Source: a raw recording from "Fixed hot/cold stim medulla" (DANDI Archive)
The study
Live larval zebrafish are imaged by two-photon microscopy while the water flowing past them is warmed and cooled, to ask how medulla neurons represent hot and cold stimuli. Planes through the hindbrain were recorded one after another, each during its own run of about the same 18 min sequence.

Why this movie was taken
It is one plane (index 19) of many, from fish 62, 5 days post fertilisation, nac -/-; Elavl3-H2B:GCaMP6s. It was not chosen for its content and may be uneventful. The plane was aimed at the medulla but may include neighbouring regions. The single grey panel shows nuclear GCaMP6s: each small spot is a nucleus, brighter when its neuron is active. There are 171 frames, 0-1068 s, each a 6.3 s average of 15 raw frames, so faster changes are blurred; pixels 0.893 µm. Approximate temperatures: 24.6 °C until 42 s; cooling to 20.4 by 85 s; stepwise warming to 31.0 by 226 s; held to 318 s; cooling to 20.6 by 425 s, drifting to 19.1 by 504 s; stepwise warming to 30.1 by 675 s; held to 737 s; stepwise cooling to about 19.2 by 977 s; warming to 26.0 by 1016 s, ending at 26.8. Smoothing 1.3 px, fixed contrast, gamma 0.75; no motion or bleaching correction. Fine speckle is photon noise; focus may drift; orientation may be rotated or mirrored.

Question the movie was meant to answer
Does the fluorescence of nuclei in this plane change with water temperature, and if so, where, when and in which direction?

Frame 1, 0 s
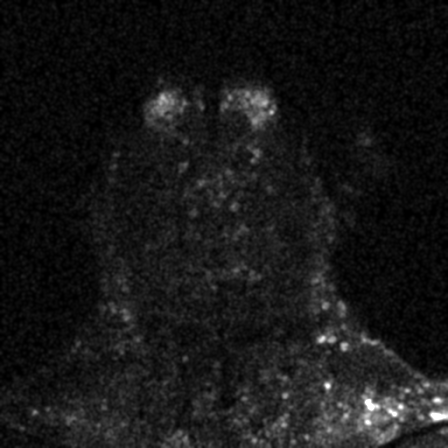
The system is the hindbrain of a 5-day-old larval zebrafish. Its medulla receives thermal information and feeds premotor circuits that adjust swimming. In larval zebrafish generally, trigeminal sensory neurons in the head detect water temperature and send axons into the hindbrain, where some neurons follow temperature level and others its rate of change, with heat and cold partly separated. When a neuron fires, calcium enters the cell and reaches the nucleus, where GCaMP6s brightens. The nuclear signal lags spiking and decays over seconds, so it suits slow temperature steps. The experiment will swing the water through cold and hot twice, asking which nuclei follow, in which direction, and whether they repeat.

At 24.6 °C, before any change, most of the neural tissue is dim. Two dense paired clusters flank the midline at the narrow end, probably the caudal medulla; if the plane is ventral they could be the inferior olives, but this is a guess. Scattered brighter nuclei lie between them and the wide end. The brightest cells lie laterally at the wide end on one side only, perhaps including trigeminal ganglion or nearby cells; a tilted plane could explain the asymmetry. One frame cannot separate ongoing firing from high indicator expression, so this is only the baseline.

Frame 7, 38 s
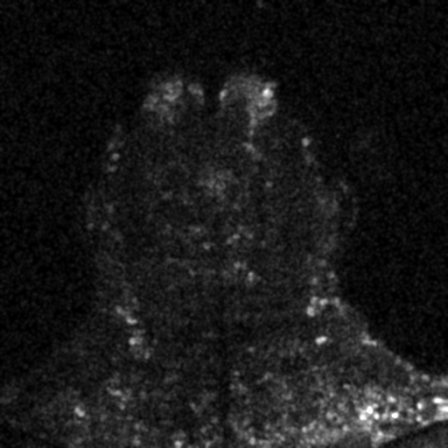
The water is still at 24.6 °C, so the hindbrain has received no thermal stimulus, and this interval shows no temperature response. Different neurons have come into view: in the lateral group near the wide end, several round nuclei vanish within about 13 s while a neighbouring row appears. Over the same period the tissue edge bulges outward and the paired clusters change outline. Neurons do not move this fast, and firing would not reshape tissue borders, so the focal plane has probably settled to another depth. Most of the shift is over by about 20 s.

A chain of nuclei has also emerged on the opposite lateral side, which favours a tilted plane over one-sided activity as the cause of the earlier asymmetry. One nucleus in a caudal cluster is brighter at 38 s, perhaps from spontaneous firing, but a single frame cannot establish that. The last 20 s make a safer pre-cooling baseline than 0 s.

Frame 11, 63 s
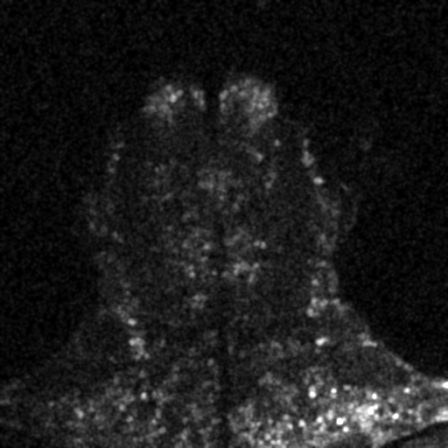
Cooling has begun, and neurons on both sides of the hindbrain midline are becoming more active, the first plausible thermal response. Paired groups of nuclei midway along the tissue brighten from about 50 s and are stronger at 63 s, when the water is probably near 22.5 °C. Toward the wide end, many separate nuclei also brighten, most strongly on the side that was already bright. A short row along that side's lateral edge joins them.

The tissue shifts slightly at 50 s, perhaps because the fish moved, then returns. The nuclei stay bright afterwards, while the lateral loop of cells and the isolated bright nucleus beside it hardly change. This favours calcium entry over refocusing, though a small depth change is not excluded. Cold-driven input is one explanation; arousal or motor activity is another, and level cannot yet be separated from cooling rate.

The caudal nucleus that was bright at 38 s has faded, consistent with a spontaneous burst before cooling.

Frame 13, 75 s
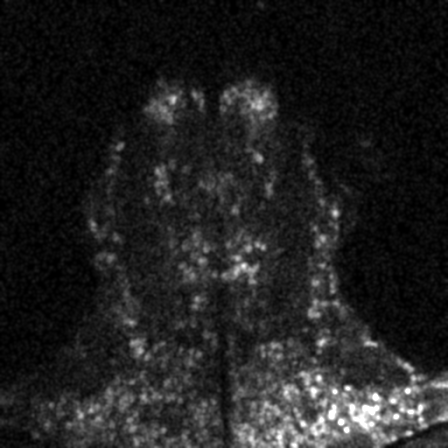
Neurons on both sides of the medulla midline are driven harder as the water cools to roughly 21.4 °C. The medial paired groups barely change up to 69 s, then gain about 40-55% in one 6 s frame at 75 s. The same nuclei brighten in the same arrangement, which fits growing calcium entry better than a new focal plane. A short column of nuclei lateral to the midline, on the side with the dimmer wide end, is faintly visible at 69 s and clear by 75 s, with a weaker counterpart across the midline, so these cells are probably recruited by cooling too. The bright side of the wide end rises by about half.

Some refocusing contributes: the midline cleft is sharper and different nuclei appear along the lateral edges. The isolated nucleus beside the lateral loop, however, keeps its brightness while faint neighbours begin to show around it, so a general gain in signal does not explain the rise. Whether cold level or cooling rate drives these cells cannot yet be told, and arousal or movement could recruit them together.

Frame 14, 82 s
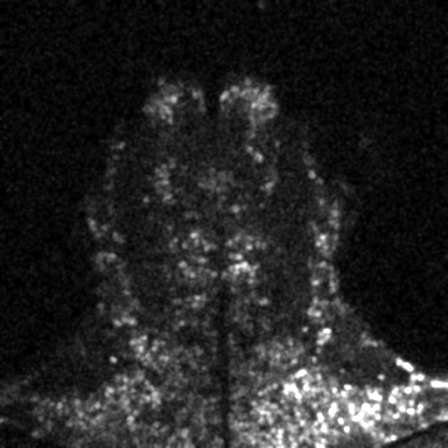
Neurons across the whole plane reach a joint peak as the water nears its first minimum, at about 20.7 °C. The medial groups beside the midline rise further, by about a fifth on the side with the dimmer wide end and only slightly on the other, and the lateral column recruited at 75 s holds its level. Both sides of the wide end gain about a fifth, and marginal cells on the bright side become intense.

New cells join. A curved row of nuclei lights up directly beside the isolated compact nucleus, which itself stays unchanged, and two nuclei at mirror positions lateral to the midline brighten, the one on the brighter side more strongly. A steady landmark next to cells that brighten about fourfold argues for firing rather than refocusing alone, although some rearrangement toward the wide end suggests a small depth change as well.

So many regions peaking within one or two frames could mean a widespread cold drive, or a bout of arousal or swimming provoked by it. With cooling barely finished, level and rate cannot be separated.

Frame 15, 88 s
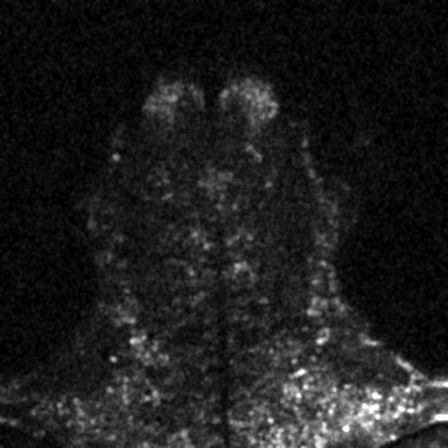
Neurons in the medial medulla abruptly lose their cooling-driven activity as the water reaches its minimum and begins to turn, near 20.4 °C. The groups on both sides of the midline lose over 40% of their signal in one frame at 88 s, although one group stays relatively bright. Because the water is still at its coldest, this favours coding of cooling rate, or adaptation, over simple cold level.

The loss is shared by most of the plane: the wide end drops by about 40% near the midline and less at its lateral margin, the lateral column halves, and the row of nuclei beside the isolated compact cell fades, while that cell holds its brightness. A common drive ending, such as a cold-evoked bout of arousal or swimming, would do this, with the fall blurred by slow decay of nuclear GCaMP6s.

The caudal clusters lose only about a tenth but look smoother, and a nucleus on the opposite lateral edge appears, so a small depth change probably adds to the drop without accounting for it.

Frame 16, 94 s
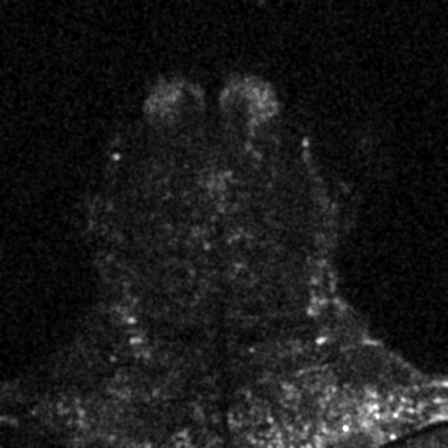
Neurons in the medial medulla have returned to about their pre-cooling brightness by 94 s, although the water, probably near 21.5 °C, is still about 3 °C colder than at the start. They therefore do not simply report cold: they followed the fall in temperature, adapted, or were silenced as warming began. The wide end is also fading on both sides, but its bright side remains somewhat above its level before cooling.

The curved row of nuclei beside the isolated compact cell has gone dark, leaving that cell alone and as bright as before. That is what cells falling silent next to a steady neighbour should look like. Marginal cells near the wide end dim with them, and thin fibre-like lines of residual signal are left visible between the nuclei there.

The caudal clusters stay fairly bright, arguing against uniform signal loss. One nucleus on the lateral edge near them brightens, through activity or a small depth change. Recovery during the second cooling would be the better test.

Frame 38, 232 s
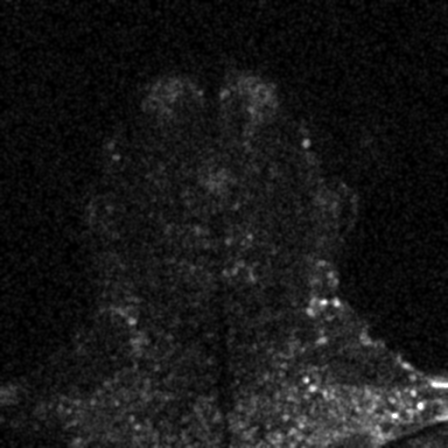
The medulla shows no broad activation as the water warms to 31 °C, but two neighbouring neurons in the lateral loop on the brighter side are probably recruited by heat. They change little while the water warms from 20 to 24 °C, begin to brighten at about 157-163 s, near 26-27 °C, roughly double by 175-188 s and stay bright through the pause near 28 °C and into the hot plateau. Another loop nucleus right beside them stays constant, which favours firing over a general shift in focus. The compact nucleus below slowly fades and the margin changes outline, so some drift is present.

Medial nuclei reappear slightly at 119-138 s, mainly on the side with the dimmer wide end, then fade again, too weakly to read as a warming response.

The caudal clusters dim gradually by about a third, in step with rising temperature. Reduced activity, dimmer GCaMP in warmer tissue, drift and bleaching could all contribute. Two nuclei newly distinct at the wide end at 232 s need to persist before counting as heat responses.

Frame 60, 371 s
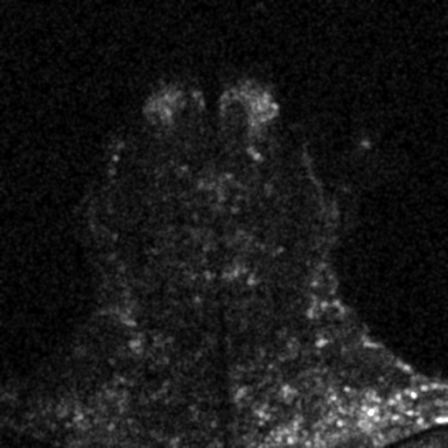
A pair of neighbouring neurons at the wide end, on the bright side, becomes the clearest heat-linked activity in this interval. The two switch on together at 232 s at about 31 °C, fall almost silent at 263 s, return by 276 s and stay on with dips until about 339 s, then are lost by 351 s as the water cools below about 28 °C. Such shared on-off episodes look like bouts of firing in the heat, perhaps tied to arousal or swimming.

Medial medulla neurons beside the midline also flicker weakly on the hot plateau. The groups visible at 327-346 s, when cooling has just begun, show much the same pattern as these plateau cells, so they look like heat-associated activity carried over and not a new response to cooling. Between about 357 and 376 s, near 27-25 °C, this pattern gives way to a different set of nuclei, faint by 371 s; changed lateral margins suggest that depth contributes to the change.

The lateral-loop pair dims from about 263 s at constant heat, consistent with adaptation. The caudal clusters brighten steadily once the water cools.

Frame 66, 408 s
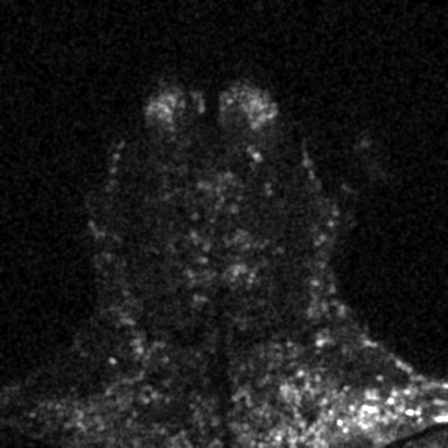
Neurons in the medial medulla are recruited as cooling continues to about 22 °C. The paired groups beside the midline are weak at 371-390 s, near 26-24 °C, then brighten on both sides from about 395 s, as the water passes roughly 23.5 °C, and by 408 s are about 25-40% above their level at 376 s. The first cooling also began to recruit medial cells near 24 °C, so activity during both coolings supports a cold-related drive with an onset around 23-24 °C. With temperature still falling, level and rate remain confounded.

Many nuclei toward the wide end brighten over the same period, most strongly on the already bright side, which gains more than half. The lateral loop dims meanwhile, which argues against a uniform gain in GCaMP brightness as the tissue cools.

Depth drift still contributes: from 390 s the smooth lateral edges give way to rows of separate nuclei, and the isolated spot outside the tissue blurs. The coming cold period, with slower cooling, should test whether activity persists.

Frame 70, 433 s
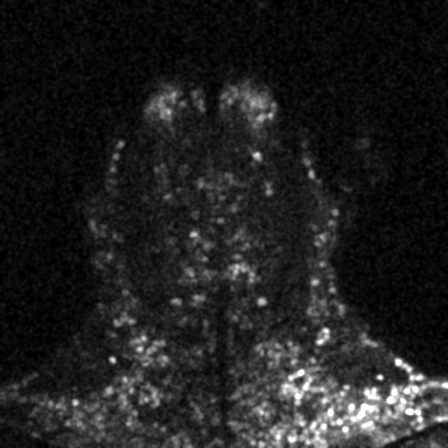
Neurons across the plane surge together as fast cooling ends near 20.6 °C and gives way to slow drift, much as they did at the first minimum. The paired medial groups gain about 15% between 427 and 433 s and stand a quarter to a third above their 408 s level, while both sides of the wide end brighten further. This late rise, as the water approaches its coldest, fits a cold-level or accumulating drive, but cooling has barely slowed, so rate is not excluded.

Two nuclei at mirror positions, lateral to the midline and nearer the wide end, become prominent at 433 s after a faint rise from about 414 s. The same two positions brightened at 82 s, so this matched left-right pair is probably recruited by strong cooling, or by a motor event that strong cooling evokes. A curved row of nuclei again lights up beside the isolated compact cell near the lateral loop, which stays nearly constant. A cluster toward the dimmer side of the wide end brightens more gradually from 415 s.

A small depth change may sharpen nuclei too, but the repeated recruitment of the same cells makes it an unlikely main cause.

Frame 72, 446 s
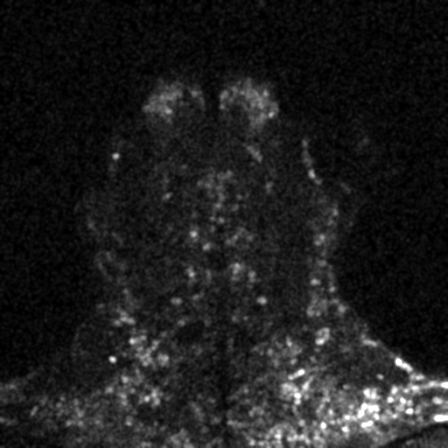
Neurons across the plane peak at 433-440 s, about 10-15 s after fast cooling ended, then fall together although the water is still cooling slowly, near 20.2 °C. By 446 s the paired groups beside the midline, the bright side of the wide end and the curved row beside the compact nucleus have all lost roughly a quarter to a half of their signal. Falling activity in continuing cold fits adaptation, a rate-driven response ending with the fast ramp, or a cold-evoked bout finishing. The first cooling ended with a similar shared drop.

The mirror-image pair is brightest at 440 s and still clear at 446 s, so it outlasts a single frame.

Most nuclei keep their arrangement while they dim, and the caudal clusters lose only about a tenth, so a wholesale change of focal plane is unlikely. Locally, a round nucleus just below one caudal cluster becomes an oblique streak and the opposite lateral chain thins, which suggests a small tilt or depth shift. Thin fibre-like lines show between the dimming nuclei at the wide end, as they did after the first cooling.

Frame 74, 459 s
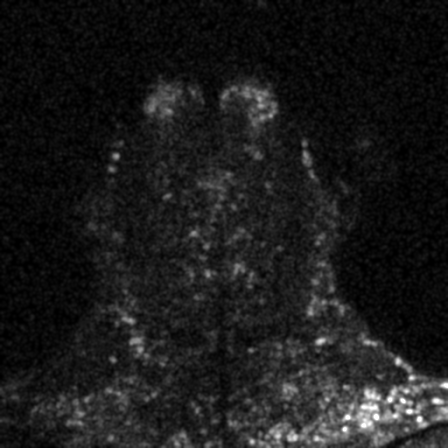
Neurons in the medial medulla settle to a lower level although the water is still cooling slowly, at about 20 °C. The paired groups beside the midline dim further by 452 s, then hold to 459 s, with several of the same nuclei recognisable on both sides. The wide end falls further over the same frames. A large transient followed by a small remainder fits a response to fast cooling, or adaptation, with at most a modest cold-level component.

The mirror-image pair decays to a faint trace by 459 s. Its slow fading is what indicator decay after a burst would give, so the pair shows no sustained cold firing.

The curved row of nuclei beside the lateral loop goes dark, leaving the one compact cell, which stays about as bright throughout. The same sequence followed the first cooling, so these neighbours appear to be transiently recruited near the coldest point on both occasions. Nuclei reappear in the opposite lateral chain, so slight depth drift continues, and because it may itself follow temperature, it limits how far single edge cells can be trusted.

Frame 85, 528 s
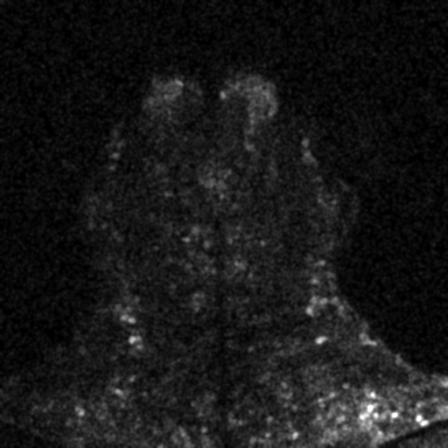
Neurons in the medial medulla keep a low level of activity through the slow cold drift, then lose some of it once warming begins. The paired groups beside the midline hold nearly constant from 459 to about 508 s, near 19-20 °C, with several nuclei recognisable on both sides. That is over a minute after fast cooling ended, longer than nuclear GCaMP6s decay should account for. So the earlier decline may have left a cold-level component, although baseline expression or continued slow cooling could also sustain this signal.

By 528 s, near 21 °C, these groups are fainter, as after the first cooling. Loss of cold drive or suppression by warming fits. The lateral loop and the compact nucleus beside it stay steady, arguing against uniform signal loss. However, the wide end has been dimming since before warming, its marginal row fades, and the caudal clusters become smoother, so slow depth drift contributes.

The mirror-image pair does not return. It was active only around the end of each fast cooling, so it does not signal steady cold.

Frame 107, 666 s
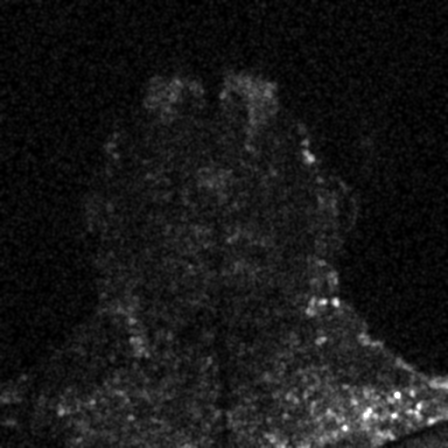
Two neurons in the lateral loop on the brighter side are recruited again by heat, strengthening the case for a warming response. The neighbouring nuclei change little through the warming to 24-25 °C, brighten abruptly at about 641 s, when the water has just begun its fast rise and is near 26 °C, and stand out at 666 s, near 29 °C. They are the pair that brightened near 26-27 °C in the first warming. Warming from 20 to 24 °C left them quiet both times, so the onset fits a threshold near 26 °C, though a steep rise from an already warm state would also explain it. A loop nucleus right beside them stays constant, which argues against refocusing alone, but the compact nucleus below fades and the opposite lateral chain blurs, so some temperature-linked shift is likely.

Medial medulla neurons lose most of their distinct signal by 666 s. Separate nuclei flare at 553 and 597 s, suggesting brief spontaneous or motor-related firing during the decline. Loss of cold drive fits, but caudal clusters dim too, so drift or heat-dimmed GCaMP contributes.

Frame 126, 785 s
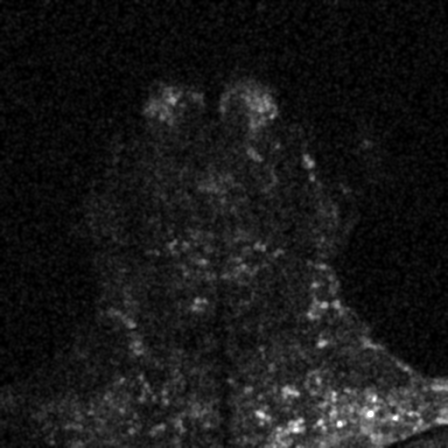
A pair of neighbouring neurons at the wide end is active again on the second hot plateau, the same two that flickered on the first. They switch on together from about 684 s, near 30 °C, stay bright to 729 s, drop out at 734-747 s, return at 753-759 s as cooling starts and are lost by 778 s, near 28 °C. Recurrence in the same cells at the same temperatures, with shared pauses, makes heat-associated firing in bouts the likeliest reading; arousal or swimming in hot water could drive it.

Medial medulla nuclei also brighten on the plateau, at 704-729 s, alongside the pair. At 785 s, near 28 °C, paired medial groups, the caudal clusters and the wide end brighten sharply in one frame. The medial pattern still resembles the hot-plateau set, and the tissue is slightly displaced, so this looks like a brief event, perhaps with movement, and not a distinct response to falling temperature.

The lateral-loop pair stays bright to about 715 s, then weakens around 729-741 s, before the water has cooled appreciably. This repeats its early decline at constant heat and fits adaptation better than steady coding of heat, though drift remains possible.

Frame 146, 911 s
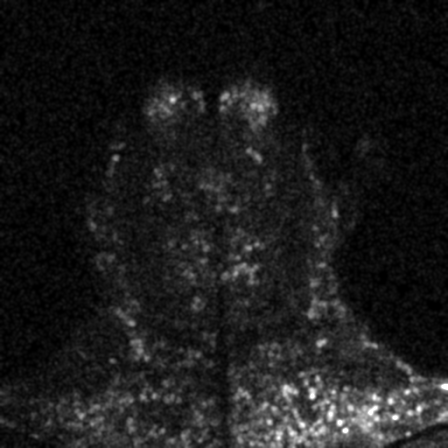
Neurons in the medial medulla stay quiet through most of this slow, stepwise cooling and are recruited only below about 24 °C. The brief activity seen at 785 s has subsided by 797 s, and by about 828 s, near 25.6 °C, its hot-plateau pattern has given way to the set of nuclei seen in the cold, still faint. These are weakest around 860-880 s, near 24-25 °C. The bright side of the wide end then begins to rise from about 885 s, near 24 °C, and at 911 s, near 22 °C, nuclei on both sides of the midline and at the wide end brighten together. The first two coolings also recruited these cells at about 23-24 °C, so a common cold threshold, with falling temperature as an added requirement, is simpler than two separate phases.

The medial step at 911 s is abrupt, so one temperature step or a motor event may have triggered it. The lateral loop, compact nucleus and oblique streak stay much the same, favouring calcium entry over wholesale refocusing, although extra nuclei along the opposite edge suggest some depth shift. The short lateral column seen in the first cooling also reappears.

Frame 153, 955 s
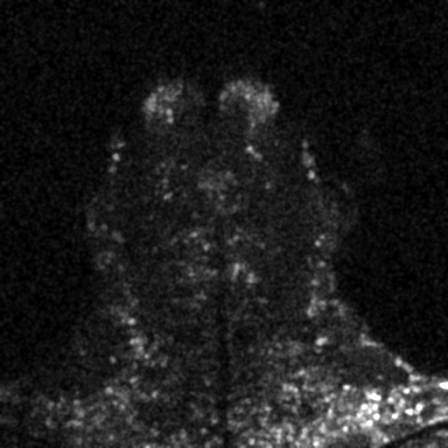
Neurons in the medial medulla surge a second time and then stay active as the water cools from roughly 22 to below 20 °C. After the step at 911 s the paired groups fall to about half that rise at 917-923 s, and the short lateral column fades. At 929 s, as the faster cooling ends near 20.4 °C, nuclei on both sides of the midline brighten again to the same height. They settle to a somewhat lower level that holds to 955 s, with two neighbouring patches on the brighter side the most prominent. Activity lasting more than 20 s after the ramp slows is too long for simple indicator decay and supports a cold-level component, while the two sharp peaks suggest responses to steps in cooling or motor events on top of it.

The mirror-image pair lateral to the midline also brightens weakly, its third appearance near the end of a fast cooling.

The lateral part of the bright wide end is at its strongest from about 923 to 942 s, whereas nuclei nearer the midline were already bright at 911 s. The lateral loop and compact nucleus stay steady, but the caudal clusters change outline, so slow drift probably contributes.

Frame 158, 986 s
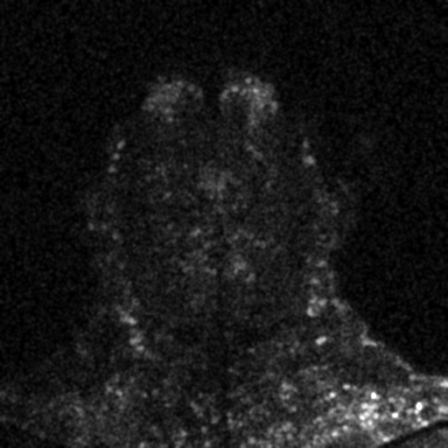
Neurons in the medial medulla keep a moderate level of activity through the coldest water, near 19 °C, then lose drive as warming starts. The paired groups decline somewhat after 955 s but hold from about 961 to 980 s, with the two neighbouring patches beside the midline on the brighter side still the clearest. That is some 50 s after the last surge, which supports a modest cold-level component. At 986 s, near 20 °C, the patches and the nuclei across the midline become fainter and less distinct. Dimming around the turn to warming also followed the two earlier cold periods, so relief from cold or suppression by warming is plausible, but this is one frame and must persist.

Neurons at the wide end dim gradually from about 961 s, before warming, so that part of their loss is not a warming response. The marginal nuclei and the oblique streak below one caudal cluster fade over the same period, while the compact nucleus stays bright. This uneven loss fits slow depth drift, and the lateral loop's change to a ring-like outline at 986 s suggests that refocusing also affects the final drop.

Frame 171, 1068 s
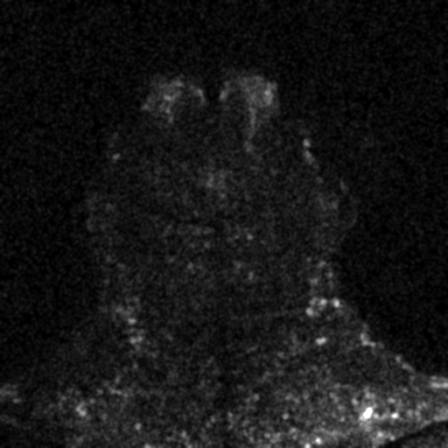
Neurons in the medial medulla lose their cold-period activity early in the warming, so the drop flagged at 986 s was not a one-frame flicker. They are back near baseline by 992-999 s, when the water is only 21-22 °C, a temperature at which the same cells were active while cooling. Direction of change therefore matters as well as temperature: relief from cooling or suppression by warming fits, and slow indicator decay would have worked the other way. Isolated faint nuclei are left from 1030 to 1068 s. The compact nucleus and lateral loop stay visible, arguing against uniform signal loss, but the streak below one caudal cluster straightens and the lateral chains change, so depth drift contributes.

Warming recruits no broad population. The lateral-loop pair brightens partly at about 1042 s and again by 1068 s, at 26-27 °C, close to the temperature at which it came on in both earlier warmings. Two neighbouring wide-end nuclei flare at 1011 s and are gone by 1030 s, probably a brief burst.

Across the movie, medial and wide-end activation during all three coolings is the best-supported response; the heat responses of a few cells are weaker but repeat.

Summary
In larval zebrafish generally, trigeminal neurons detect water temperature and drive hindbrain circuits that adjust swimming. Firing raises nuclear calcium, which brightens H2B:GCaMP6s with a lag of seconds.

Here, paired groups of medial neurons, probably in the medulla, and many neurons at the wide end became more active in all three coolings, starting at about 23-24 °C. Activity rose from 50 s and surged to a shared peak at 75-82 s, rose again from about 395 s to a peak at 433-440 s, and in the slow third cooling stepped up at 911 s and 929 s. Each surge fell while the water was still cold. A lower level lasted to about 508 s and 980 s, then faded with warming.

In the heat, a pair of wide-end neurons fired in episodes on both plateaus (232-345 s, 684-759 s), alongside weak medial activity in a pattern different from the cold one. Two lateral-loop neurons brightened in both large warmings, from about 160 s and 641 s, and dimmed at constant heat.

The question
Yes for cooling. Nuclei on both sides of the midline and at the wide end brighten as water cools below about 24 °C: the average medial nucleus more than doubled at the first two minima and gained about 50% at its peaks in the third cooling. Direction matters too: near 21-22 °C medial cells were active while cooling (63-69, 408-420, 911 s) but at or near baseline while warming (94-100, 528, 992-998 s), the opposite of what indicator lag would produce. Persistence to 508 and 980 s suggests a smaller cold-level component. Refocusing alone is unlikely, because steady landmark nuclei sit beside cells that brighten. Two other planes from this fish and one from another fish also brighten in each cooling. Movement or arousal evoked by cold is not excluded. Activity at 327-346 s and 785 s resembles the hot-plateau pattern, so it is not a cooling onset. Heat activation is limited to a few cells. The caudal clusters vary smoothly and inversely with temperature, which indicator brightness or depth drift could explain.

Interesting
1. Two neurons at mirror positions across the midline brightened together near the end of each fast cooling: at 82 s, strongly at 433-446 s and weakly at 929-955 s. They could be a matched premotor pair recruited by strong cooling. I am confident of the recurrence, much less of its meaning. Recording tail movements alongside their activity over many trials would test this.

2. Two neighbouring wide-end neurons switched on together on both hot plateaus, above about 28-30 °C, and paused together (263 s; 734-747 s). This suggests heat-driven bouts, perhaps of arousal or swimming. Confidence is moderate, because other cells at this site are also active in the cold. Longer hot plateaus with tail recording would separate sensory from motor drive.

3. The lateral-loop pair came on near 26-27 °C in both large warmings, partly again at 1042-1068 s, and dimmed at constant heat, suggesting a threshold with adaptation. Confidence is moderate: a neighbouring nucleus stayed constant, but nearby outlines changed. Hot steps of different sizes with a calcium-insensitive nuclear marker would distinguish firing from tissue displacement.

